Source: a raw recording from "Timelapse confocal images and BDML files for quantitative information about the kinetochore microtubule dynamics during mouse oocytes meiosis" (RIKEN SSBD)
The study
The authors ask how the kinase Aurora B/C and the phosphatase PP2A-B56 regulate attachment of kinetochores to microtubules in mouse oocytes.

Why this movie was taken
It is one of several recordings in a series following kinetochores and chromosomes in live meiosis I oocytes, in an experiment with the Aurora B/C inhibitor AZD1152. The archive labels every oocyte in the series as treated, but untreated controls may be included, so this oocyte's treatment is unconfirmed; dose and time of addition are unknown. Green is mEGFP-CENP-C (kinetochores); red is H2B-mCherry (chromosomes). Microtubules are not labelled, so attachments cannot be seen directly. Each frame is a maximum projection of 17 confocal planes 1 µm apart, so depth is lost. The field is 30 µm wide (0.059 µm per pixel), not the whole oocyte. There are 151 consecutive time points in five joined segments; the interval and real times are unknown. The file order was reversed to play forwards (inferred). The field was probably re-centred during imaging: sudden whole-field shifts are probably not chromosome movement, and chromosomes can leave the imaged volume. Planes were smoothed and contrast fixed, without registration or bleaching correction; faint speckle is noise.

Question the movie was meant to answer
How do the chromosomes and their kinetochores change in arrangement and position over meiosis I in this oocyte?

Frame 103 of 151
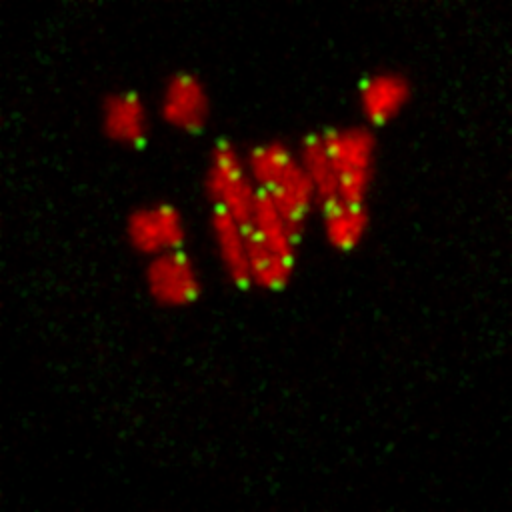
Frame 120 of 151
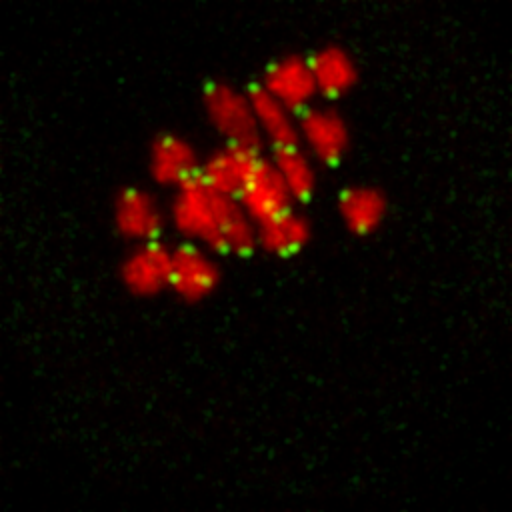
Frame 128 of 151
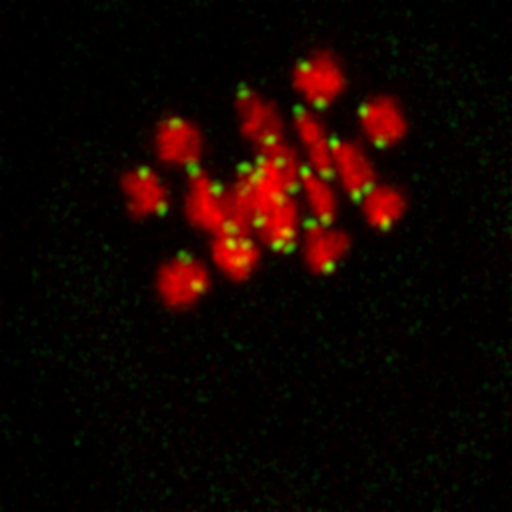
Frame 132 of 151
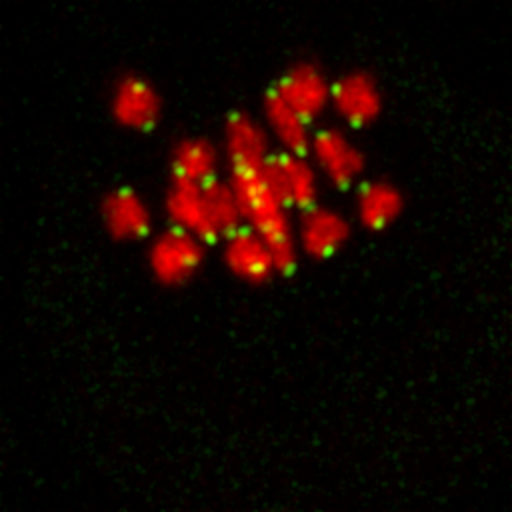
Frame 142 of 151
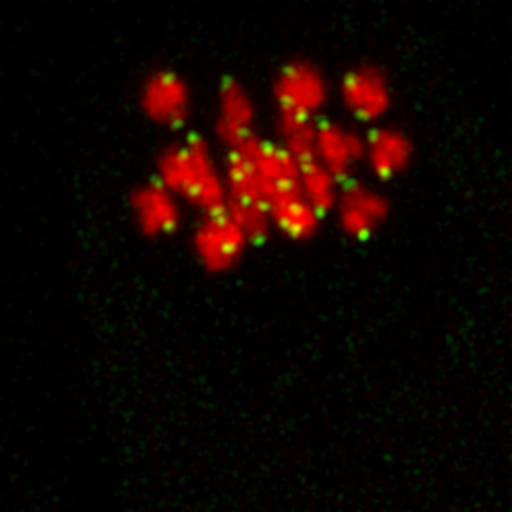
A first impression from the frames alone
The apparent loss of the metaphase plate may partly be a level plate seen obliquely after the spindle tilted. The notes read frames 87-145 as bivalents failing to stay at one equator. Several features would also appear if the spindle axis tilted out of the image plane. The group becomes a filled, roughly round patch with compact bivalents on both sides of an overlapped core. Many CENP-C spans fall from about 4.5-5 to 2-3 µm while still pointing along one axis. Outliers that looked weakly attached then stretch in both directions, and homologues sort in an orderly way at frames 146-147. In projection, a tilted disc looks staggered and its bivalents look shorter. Against a tilt-only account, spans near 4-4.5 µm coexist with spans near 2.5 µm, neighbours move relative to each other, and the sets are 21 µm long in projection at frame 147, which leaves little room for strong tilt then. A mixture of tilt and real sliding is likely. This matters because misalignment is the phenotype used to judge the treatment.

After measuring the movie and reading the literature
A tilted plate may partly mimic misaligned chromosomes
In one mouse egg, chromosomes that seem scattered off the equator late before division may partly be an evenly leaning plate seen at an angle, because all 10 that could be scored point their arms outward as on a tilted disc; depth was not recorded, so the lean itself is inferred.

Late in meiosis I this oocyte seems to lose its metaphase plate: a stretched core is surrounded by compact bivalents on both sides of the equator. The first reader suggested a level plate seen obliquely. The test that would settle this, a 3D fit in the original planes, cannot be run, because the maximum projection removed depth. The projection itself could create part of the appearance.

The arrangement is real. The claimed fall of many spans from 4.5-5 to 2-3 um is not seen in the outer bivalents: their median span is 2.3 um before frame 112 and 2.4-2.5 um after, and they are about as wide as long. They are unstretched bodies, not foreshortened rods. Stretched inner and unstretched outer bivalents are described in mouse oocytes (PMC12457643).

I used a cue that survives projection. Outer bivalents carry kinetochores towards the spindle and arms outward. On a leaning plate the arms should also point outward along the projected axis; on a level spindle with chromosomes merely slid along it, they should not. At 121-145, 10 of 10 scorable bivalents point outward along the axis, and the trend is robust to centre, threshold and averaging (slope about 0.05, permutation p below 0.001). In L9, seen nearly end-on, 13 of 15 do; in L10, strung along the axis, 9 of 28; in L5 late, 8 of 14.

Several results weaken this. At 87-112, 8 of 9 also point outward, though the slope is small and not significant, so a lesser lean or a barrel-shaped spindle is not excluded there. Frames 73-86 give a weak positive. One noisy L5 window that looks edge-on gave a similar slope. Spans do not shorten together. Core rods shorten, but they do so in L5 too. A curved spindle surface should make pairs fan out; at 121-145 they hardly do. Only isolated bivalents, 13 of 20, were measured.

If the axial slope, 0.56 of the transverse one, is read as tilt's share of axial variance, the lean is about 25-37 degrees and shortens spans by 9-20%. This is inference on an idealised rim. Real scatter must supply the rest.

Anaphase is orderly, which shows bi-orientation rather than tilt; the fading lower set at 148-151 suggests an out-of-plane axis only by then.

I put about 65% on tilt contributing materially at 121-145, in this one oocyte. Misalignment scored from this projection may therefore be overstated there. Treatment is unknown, so nothing follows about the inhibitor, and why the axis would lean is untested. The likely source paper could not be read.

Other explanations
1. Real misalignment with the axis in plane, alone, at 121-145: about 20%. FOR: outer spans unchanged; spans not correlated; bivalents shift relative to each other (median residual 0.3-0.5 um per frame, includes localisation error). AGAINST: 10 of 10 arms outward along the axis, versus 9 of 28 in L10 where chromosomes are strung along the axis.

2. Bivalents on a rounded or barrel spindle surface lying in plane: about 10%. FOR: also gives outward arms along the axis; fits 8 of 9 at 87-112, where pairs do fan (-0.40 deg/um2). AGAINST at 121-145: fan -0.13 (-0.25 to 0.04) versus -0.57 to -1.17 predicted for spheres of radius 10 and 7 um. A mild barrel is not excluded.

3. Real shortening of bivalents late in metaphase. FOR: core rods shorten, and do so in L5 (90th percentile 5.36, 5.19, 3.94 um). AGAINST for outer ones: no span change. May coexist with tilt; rod length does not discriminate.

4. Analysis artefact: about 5%. Survives alternative centre, threshold, per-bivalent averaging and leave-one-out. Only isolated bivalents are measured, so selection remains possible.

Anaphase does not decide it. The orderly split shows bi-orientation. Set centres are 11.4 um apart at 147 and 18.1 at 151; the lower set's spots fall 17, 15, 4, 1 at 148-151 and the upper set's kinetochore lead falls 1.39 to 0.43 um, compatible with an out-of-plane axis then, after the window in question.

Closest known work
PMC12457643 (Mishina et al. 2025, passages opened) is nearest. SAME: mouse oocyte meiosis I; prometaphase belt (citing Kitajima 2011); inner bivalents stretch earlier than outer ones (citing Takenouchi 2024); stretched inner and unstretched outer bivalents in Kif11 heterozygotes; plate and spindle axis fitted in 3D by principal components. DIFFERS: genotype study with 3D data, no tilt read from arm direction in a projection. What is left as new: only that 2D cue, untested against depth.

PMC7363986 (passages opened): summarises Yoshida 2015 on stretching and attachment correction; nothing on view angle.

PMC7253481 (passages opened): oocyte spindle bipolarisation methods; nothing on this point in the passages read.

PMC6680117 (not opened, abstract): 3D chromosome dynamics in meiosis II.

One search for tilt mistaken for misalignment found no such report.

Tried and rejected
- 3D fit of axis and spans: impossible, planes not available.
- Tracking all kinetochores for 3D reconstruction: too fragmented; only one track spans nearly all of frames 100-146.
- Common-mode test (tilt should shorten all spans together): mean correlation 0.16 over 22 pairs; does not support tilt, and weak because a 30 deg lean changes spans little.
- Core rods as a tilt gauge: few, and they shorten in an edge-on movie too.
- Two-cluster separation before frame 147: splits the plate across its width, meaningless there.
- L5 61-75 as an in-plane negative: shows a slope of 0.033, 15 of 18 outward. Calling it an obliquely seen belt is an after-the-fact reading, so it was not used as a control.
- Frames 113-120: 7 bivalents, 3 of 4 outward, p 0.32, undecided.

